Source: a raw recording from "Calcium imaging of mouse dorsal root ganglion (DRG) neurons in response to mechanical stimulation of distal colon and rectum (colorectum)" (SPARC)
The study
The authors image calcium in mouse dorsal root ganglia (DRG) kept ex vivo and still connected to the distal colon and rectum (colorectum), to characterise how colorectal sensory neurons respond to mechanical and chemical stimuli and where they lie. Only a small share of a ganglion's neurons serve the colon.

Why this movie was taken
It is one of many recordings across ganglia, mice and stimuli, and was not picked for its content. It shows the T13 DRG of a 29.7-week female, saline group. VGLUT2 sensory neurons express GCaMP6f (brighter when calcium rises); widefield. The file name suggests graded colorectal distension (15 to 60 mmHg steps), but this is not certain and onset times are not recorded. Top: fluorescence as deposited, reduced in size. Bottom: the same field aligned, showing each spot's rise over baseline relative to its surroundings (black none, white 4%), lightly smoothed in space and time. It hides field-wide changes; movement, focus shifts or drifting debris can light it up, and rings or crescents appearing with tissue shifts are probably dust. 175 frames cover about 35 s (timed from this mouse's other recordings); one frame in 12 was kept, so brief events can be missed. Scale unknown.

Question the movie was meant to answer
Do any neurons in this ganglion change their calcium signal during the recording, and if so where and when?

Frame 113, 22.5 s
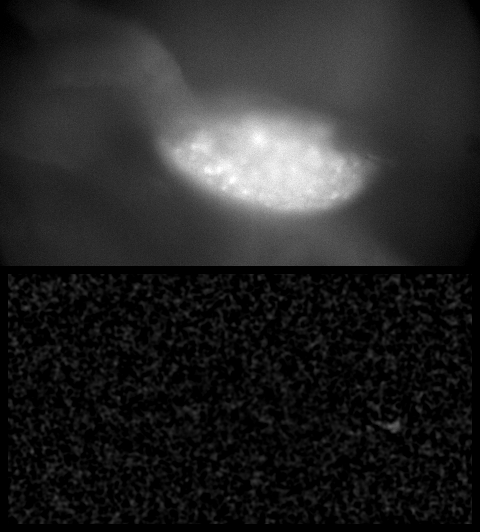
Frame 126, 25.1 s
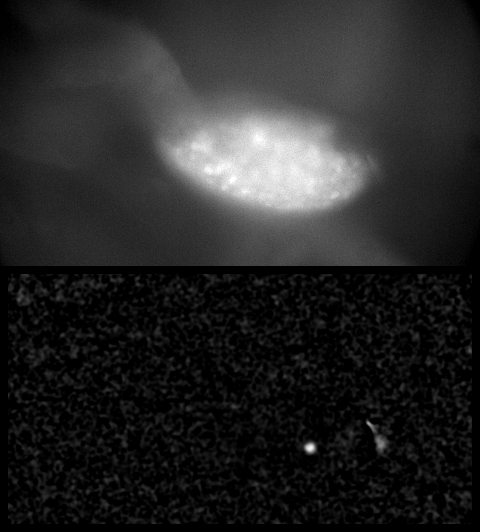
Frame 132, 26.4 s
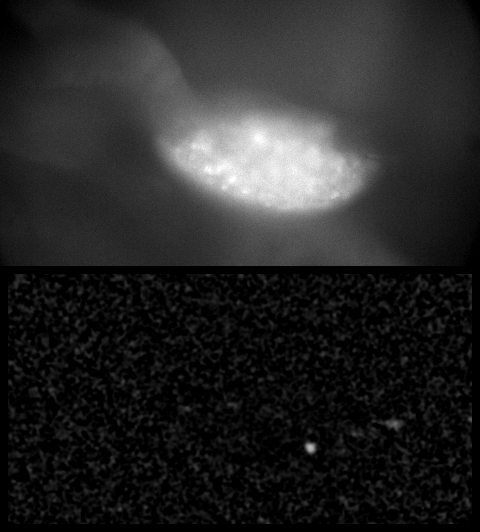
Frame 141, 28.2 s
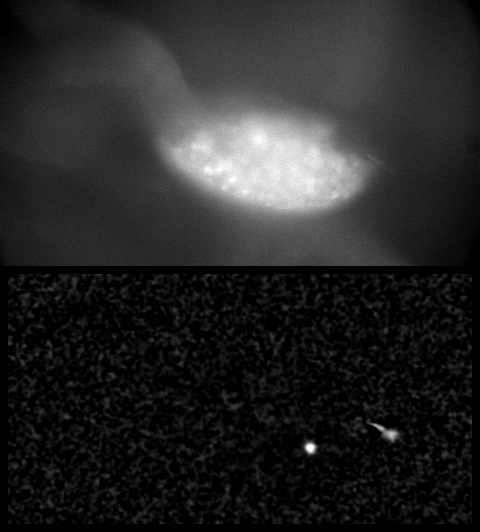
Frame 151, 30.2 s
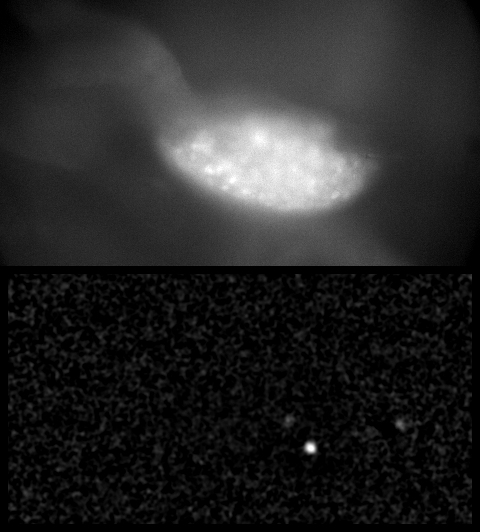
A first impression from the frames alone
A single neuron, silent for 24 s, switches on within one frame interval and stays high for about 5 s. Seen: the soma is at rest at 24.7 s, at about 4% at 24.9 s and above 6% by 25.3 s. It stays high, with one dip, until about 29.8-30 s. Its place and shape are fixed while the nearby strand changes pose and fades. Established: spikes that reach a DRG soma open calcium channels and GCaMP brightens quickly. Inference: the sharp start and roughly 5 s high state look more like a timed stimulus step driving one high-threshold afferent than irregular spontaneous firing. No stimulus time is recorded, and the cell was not seen to respond in two other recordings of this ganglion.

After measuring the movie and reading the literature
One neuron fires in one gut-stretch step
In one recording, one sensory nerve cell stayed quiet through three apparent stretches of the attached mouse colon and lit up within a fifth of a second of the fourth, but it did this only once and was not seen to respond in two other recordings of the same ganglion.

Two limits come first. The response is one event in one cell, and it was absent in both other recordings of the ganglion (0 of 2). A copy of the response injected into those recordings would have been seen with moderate blur (1.4-1.5% expected at 6 px, 0.14% and 0.06% observed) and lost only with strong defocus, which I could not measure. No pressure log or tracing exists here.

The event itself is real. In raw fluorescence the soma stays within 0.7% of baseline for 24 s, then goes from 0.13% at frame 124 to 4.26% at frame 125 and 6.2% at frame 127, dips to 3.9%, returns to about 6.5% and starts to fall just after 30 s. Without any registration the values are nearly the same, so alignment, averaging and the response panel did not create it. The first reader missed that it does not recover: 4.4% remains in the last two seconds.

The reader guessed at a timed stimulus without stimulus times. The movie contains them, because distending the colon tugs on the ganglion. Ganglion displacement against the optics' fixed shading, fitted without the neuron, shows four 5.0 s plateaus 6.5 s apart, at 5.3, 11.8, 18.3 and 24.8 s. The rhythm recurs in 3 of 3 recordings of this ganglion and, by eye, in L2 and the L6 distend1 file, and fits the published 5-s steps; L5 is less regular.

The neuron's mean change in the four steps is 0.00, 0.05, 0.02 and 5.61%. Onset falls in the same frame as step 4 and decline begins within about 0.3 s of release. Of about 165 soma-sized sites, it alone exceeds 1% in any step. Steps two and three moved the tissue as much without effect, so movement is a poor explanation. Chance remains: a random onset lands this near a step 6-7% of the time, and other cells here and in L5 change without locking.

Best reading: a high-threshold colorectal afferent recruited by the fourth step. Time-locking in one trial is seen; pressure, colorectal ending and spiking are inferred. In this ganglion steps three and four moved the tissue equally, so the 60 mmHg label rests on the protocol and other files.

This would be ordinary. The source paper defines a high-threshold class and finds many colorectal neurons in T13; a review puts such afferents above 40 mmHg. The tail is less ordinary: sister work reports recovery in 1-2 s, and here decline at matched levels is far slower after release than in the dip. Continued firing or slow calcium clearance after a long train would both explain it.

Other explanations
1. Spontaneous activity coinciding by chance (about 13%). For: no response in 0 of 2 other recordings; unlocked slow rises in this ganglion (x=249, y=144 near 11.4 s; x=288, y=152 in Lyr3 near 23-25 s); an L5 cell rises at about 1.6 s, before movement begins at about 7 s. Against: start and decline both match step 4, after 24 s of flat baseline; the unlocked events in this ganglion are smaller and slower.
2. Movement or focus artefact (about 2%). For: the step moves the ganglion by up to about 1 reduced pixel. Against: steps 2 and 3 moved it as much with 0.05% and 0.02% signal; neuron-displacement correlation before 24.7 s is only 0.12; the signal outlasts the tissue's return.
3. Another mechanical cause time-locked to the step, such as pull on nerve or ganglion (about 5%). Not excluded; equal displacement in step 3 had no effect, but tension was not measured.
4. Low-threshold neuron whose earlier responses were lost in noise: rejected for sustained responses (step means within 0.05%); a single brief spike between kept frames cannot be excluded.
5. Drifting strand: rejected; other place and time course.

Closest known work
Nearest: PMC7991386 (opened): same preparation, indicator, 5-s steps, T13 and a high-threshold class. Differs: class defined as responding from 30 mmHg; young males. What is left as new: one cell, one trial, silent in three steps, with signal after release.
PMC6513768 (opened): 791 lumbosacral afferents, 18.2% of L6 afferents high-threshold; somal GCaMP6f usually returns to baseline in 1-2 s. Differs: no T13; here about 4.4% remains 3-5 s after release.
PMC6288476 (review, opened in passages): serosal/vascular high-threshold afferents in splanchnic and pelvic pathways answer distension above 40 mmHg. Same property.
PMC6709205 (opened in passages): GCaMP6s in parvalbumin DRG neurons; more than 50 spikes can give a plateau during decay, an ordinary precedent for the tail.
PMC11017743 (opened in passages): spontaneous calcium activity in DRG neurons in pain models; supports the rival.
PMC4983623 (abstract only): high-threshold colonic mechanosensitivity declines with age in mouse.

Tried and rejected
- Ganglion registration alone jumps between levels because the deposited file seems already aligned in coarse steps (blank lines at left and top edges). Subtracting vignette movement solved this; the tracker recovered a synthetic 0.5/-0.3 px shift.
- Same soma in Lyr2 and Lyr3: no response. My earlier view that a different focal plane makes this uninformative was too generous; injection shows moderate blur would have left a visible 1.4-1.5%.
- Second weak spot (x=287, y=154), about 1.2% near 30.4 s in the main movie: counterpart in Lyr3 peaks near 25 s, so not locked.
- L5 cells as locked positive controls: not locked.
- Search for other step-locked sites: none above 1%.
- Literature search on mitochondrial calcium plateaus: no direct match.

